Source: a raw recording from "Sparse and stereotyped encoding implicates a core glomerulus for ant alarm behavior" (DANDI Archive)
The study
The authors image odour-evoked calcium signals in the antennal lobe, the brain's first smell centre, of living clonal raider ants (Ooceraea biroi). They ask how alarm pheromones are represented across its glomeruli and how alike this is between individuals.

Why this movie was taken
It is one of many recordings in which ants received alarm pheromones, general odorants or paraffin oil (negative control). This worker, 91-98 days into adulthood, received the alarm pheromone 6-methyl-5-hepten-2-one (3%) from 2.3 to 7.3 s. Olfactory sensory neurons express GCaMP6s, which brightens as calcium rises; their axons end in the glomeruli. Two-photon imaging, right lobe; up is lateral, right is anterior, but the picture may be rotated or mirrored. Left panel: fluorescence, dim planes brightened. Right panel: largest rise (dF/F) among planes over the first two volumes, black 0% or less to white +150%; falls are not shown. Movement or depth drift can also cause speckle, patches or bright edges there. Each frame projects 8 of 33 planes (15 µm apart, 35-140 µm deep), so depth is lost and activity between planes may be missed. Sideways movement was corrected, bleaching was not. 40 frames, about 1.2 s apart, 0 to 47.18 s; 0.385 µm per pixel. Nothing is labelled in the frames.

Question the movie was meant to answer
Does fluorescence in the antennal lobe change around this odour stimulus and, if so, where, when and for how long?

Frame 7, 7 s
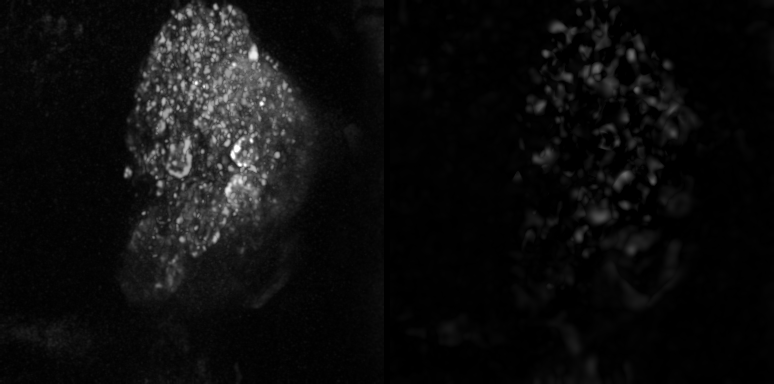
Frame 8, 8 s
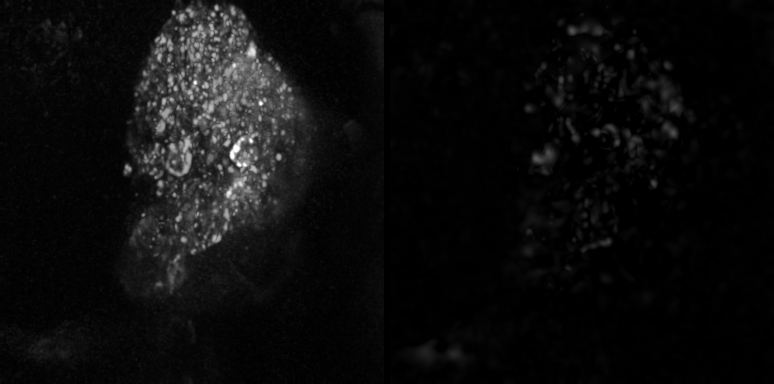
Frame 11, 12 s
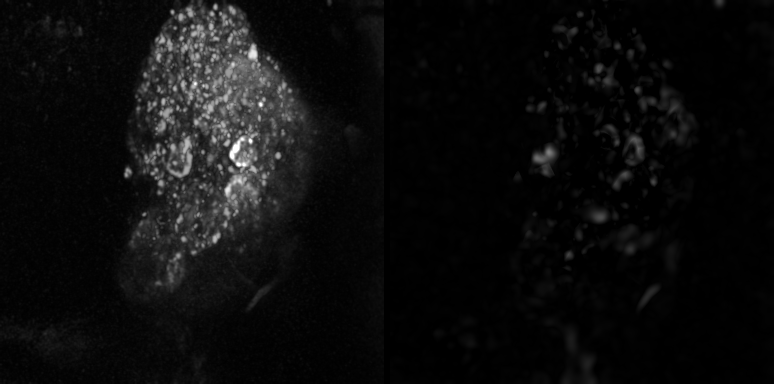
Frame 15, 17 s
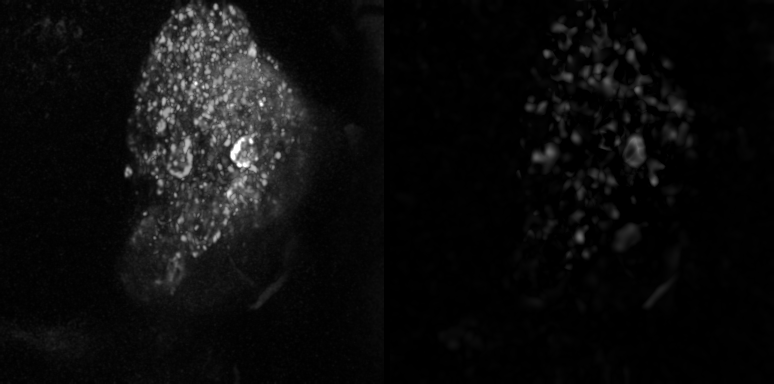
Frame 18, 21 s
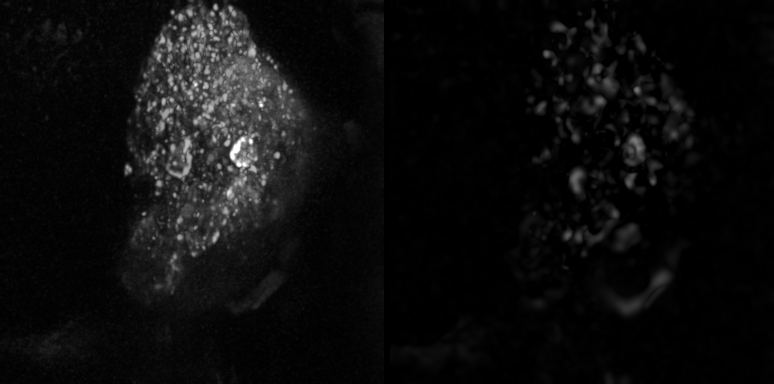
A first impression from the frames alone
One glomerulus-sized cluster rises slowly around the end of the odour and stays up for 40 s. The frames show a dF/F ring that is clear by 10 s, fills to about 30 s and is still present at 47 s, while its neighbours change with each depth shift. The notes put the rise at about 10% at 6-7 s, 55% at 30 s and 40% at the end. GCaMP6s alone usually fades over a second or so, so a 5 s pulse should not leave this plateau. Lingering odour, persistent receptor firing, slow calcium clearance, or release of presynaptic inhibition could each do it (inference). It could be an integrating alarm channel that outlasts the cue. Slow depth drift is the main rival.

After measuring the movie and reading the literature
One ant smell cluster outlasts the alarm odour
After a five-second puff of one ant alarm odour, a glomerulus-sized cluster of smell-nerve endings brightens slowly and stays bright to the end of the 47-second film, in 2 of 2 films of one ant and at a similar place in 3 of 3 other ants, but not in the 1 film of the first ant smelling isopropanol; no film without odour was available.

What is missing comes first: there is no vehicle trial, no odour trace at the antenna and no 33-plane trace, so the cause of the effect is untested.

The antennal lobe of a clonal raider ant was filmed while the antennae received 6-methyl-5-hepten-2-one for five seconds. One dense ring of sensory terminals, about the size of a glomerulus, brightens and does not return to baseline. I measured the fluorescence panel, because the dF/F panel hides falls and takes a maximum over planes. The ring is flat to 5 s, starts up at 6-7 s, is 28% up at 11 s, reaches 46-49% between 23 and 30 s and is still 22% up at 47 s (18). Meanwhile the lobe dims (9) and another dense ring loses about 20% (18). None of 304 discs of that size rises as much (14).

A projection of 8 planes, 15 µm apart, could create such a rise if the brain moved in depth, and it does move (11). In the late frames that best match the starting depth, judged from tissue away from the ring, the ring is still 33% up while other discs average 5% down (27). Its texture does change, and in two other ants the trace grows as the image departs from baseline (18, 27), so drift may add to the size.

The same ring rises again in this ant's repeat, 2 of 2 trials, with the same half-rise near 11 s (18). With isopropanol, 1 movie, it stays near baseline although other places brighten early (18, 27). Taking the place from the main movie alone, the slowest riser nearby matches the cluster in 3 of 3 other ants and beats every other window in each lobe; with isopropanol it does not (36). The late level alone does not pass this test in two of those ants, and a few other slow sites exist (36). So a stereotyped glomerulus is likely, not proven.

The late start is ordinary: the laboratory's later Methods treat volumes 1-5 as baseline because responses usually come later (23). The persistence is what stands out, since indicator decay alone should not last 40 s (established knowledge). Lingering odour, or receptors or terminals that stay active, could each do it. An integrating alarm channel is only a suggestion.

The nearest paper opened, from the same laboratory, reports sparse, reproducible alarm glomeruli but did not test this odour (32). Calcium outlasting odour in sensory axons is known in flies (24, 34), and slow returns in ant projection neurons (31). The source paper could not be opened (15) and probably plots this glomerulus, which lowers novelty.

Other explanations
1. Depth drift bringing the cluster into a sampled plane. The 8-plane, 15 µm maximum projection and the two-volume baseline could produce a rise of this kind. For: drift in every movie (11); within-cluster correlation falls to about 0.75 (18); in two other ants the trace goes up as the image departs from baseline (r = -0.64 and -0.38, 27). Against: rank 1 in depth-matched frames in 4 of 5 odour movies (rank 4 in the 48% ant), same course in the repeat, other ring falls, none with isopropanol despite comparable or larger drift (11, 18, 27). About 0.09.
2. Spontaneous or handling-related rise. For: no vehicle trial. Against: same timing in 5 of 5 movies of this odour, 0 of 1 isopropanol. About 0.05.
3. Lingering odour (given calcium is real). For: no odour trace; a ketone in oil may stick to manifold or antenna. Against, weakly: a posterior spot in the main movie is up by 4-5 s and near baseline by about 19 s, but the repeat does not reproduce it (18). About 0.4 of the mechanism.
4. Persistent receptor firing, slow calcium clearance, or altered presynaptic inhibition. For: confined to one or a few sites. No direct test. About 0.6 together.
5. Late onset as biology: weak. The lab's later Methods take volumes 1-5 as baseline 'before calcium responses were typically detected' and average the peak over volumes 9-14 (23), so onset at 6-7 s is ordinary; only the persistence is unusual.

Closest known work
Nearest opened: PMC11265976 (13, 17, 23, 32), Hart et al. 2024, same lab and method. Same: few glomeruli respond to alarm pheromones, reproducibly between ants; responses integrated to volume 40; in old ants the PGb response to 3-hexanone declines more slowly. Differs: 6-methyl-5-hepten-2-one was not in its odour panel, and no 40 s plateau is described in the text read.
- PMC5960692 (opened: 24, 34), Drosophila. Same: calcium in sensory-axon glomeruli can outlast odour ('prolonged' class), with pulses checked by photoionisation. Differs: about 20 s follow-up, fly, general odours, older indicator.
- PMC2841603 (opened: 31), Camponotus fellah. Same: ant antennal-lobe calcium with slow return over several seconds and some prolonged tonic responses. Differs: projection neurons, 1 s pulses.
- PMC13561330 (opened: 33), Aedes: recurrent sensory-neuron synapses proposed to allow persistent activity; anatomy only.
- PMC9941220 (opened: 30), alarm behaviour of this ant; no imaging.
- PMC13733831 (opened, abstract only: 21), pupal spontaneous activity.
Left as possibly new: a plateau of about 40 s in one stereotyped sensory glomerulus for this odour, unless the unread source reports it.

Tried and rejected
Rejected:
- Depth drift as the whole cause (18, 27); whole-lobe brightening or display scaling (9); sideways motion, residual shift at most 0.2 px in the main movie (11).

Measurements against my reading, all kept:
- Position scaled from the main movie, no search: discs within 10 px are at the 99th, 95th, 82nd and 70th percentile in the four other odour movies (35th in isopropanol), so the place is only roughly predictable (36).
- Late level alone fails the window test in two ants (36).
- Other slow-sustained sites exist: 1 more in the repeat, 1, 2 and 4 more in the other ants, and 1 elsewhere in the isopropanol movie (36), so such a trace alone is not unique.
- The repeat's second site (184,150), 1.43 at 15 s, has no match in the main movie (18).
- The fast posterior spot is not reproduced in the repeat (18).
- Uniform gain not shown: pixel slopes 1.03-1.14 with falling correlation; dimmest quartile 1.66, brightest unsaturated 1.19 (18, 27).
- The 48% ant ranks 4-5, not 1 (27).
- Dose effect not testable: the 48% movie is another ant.

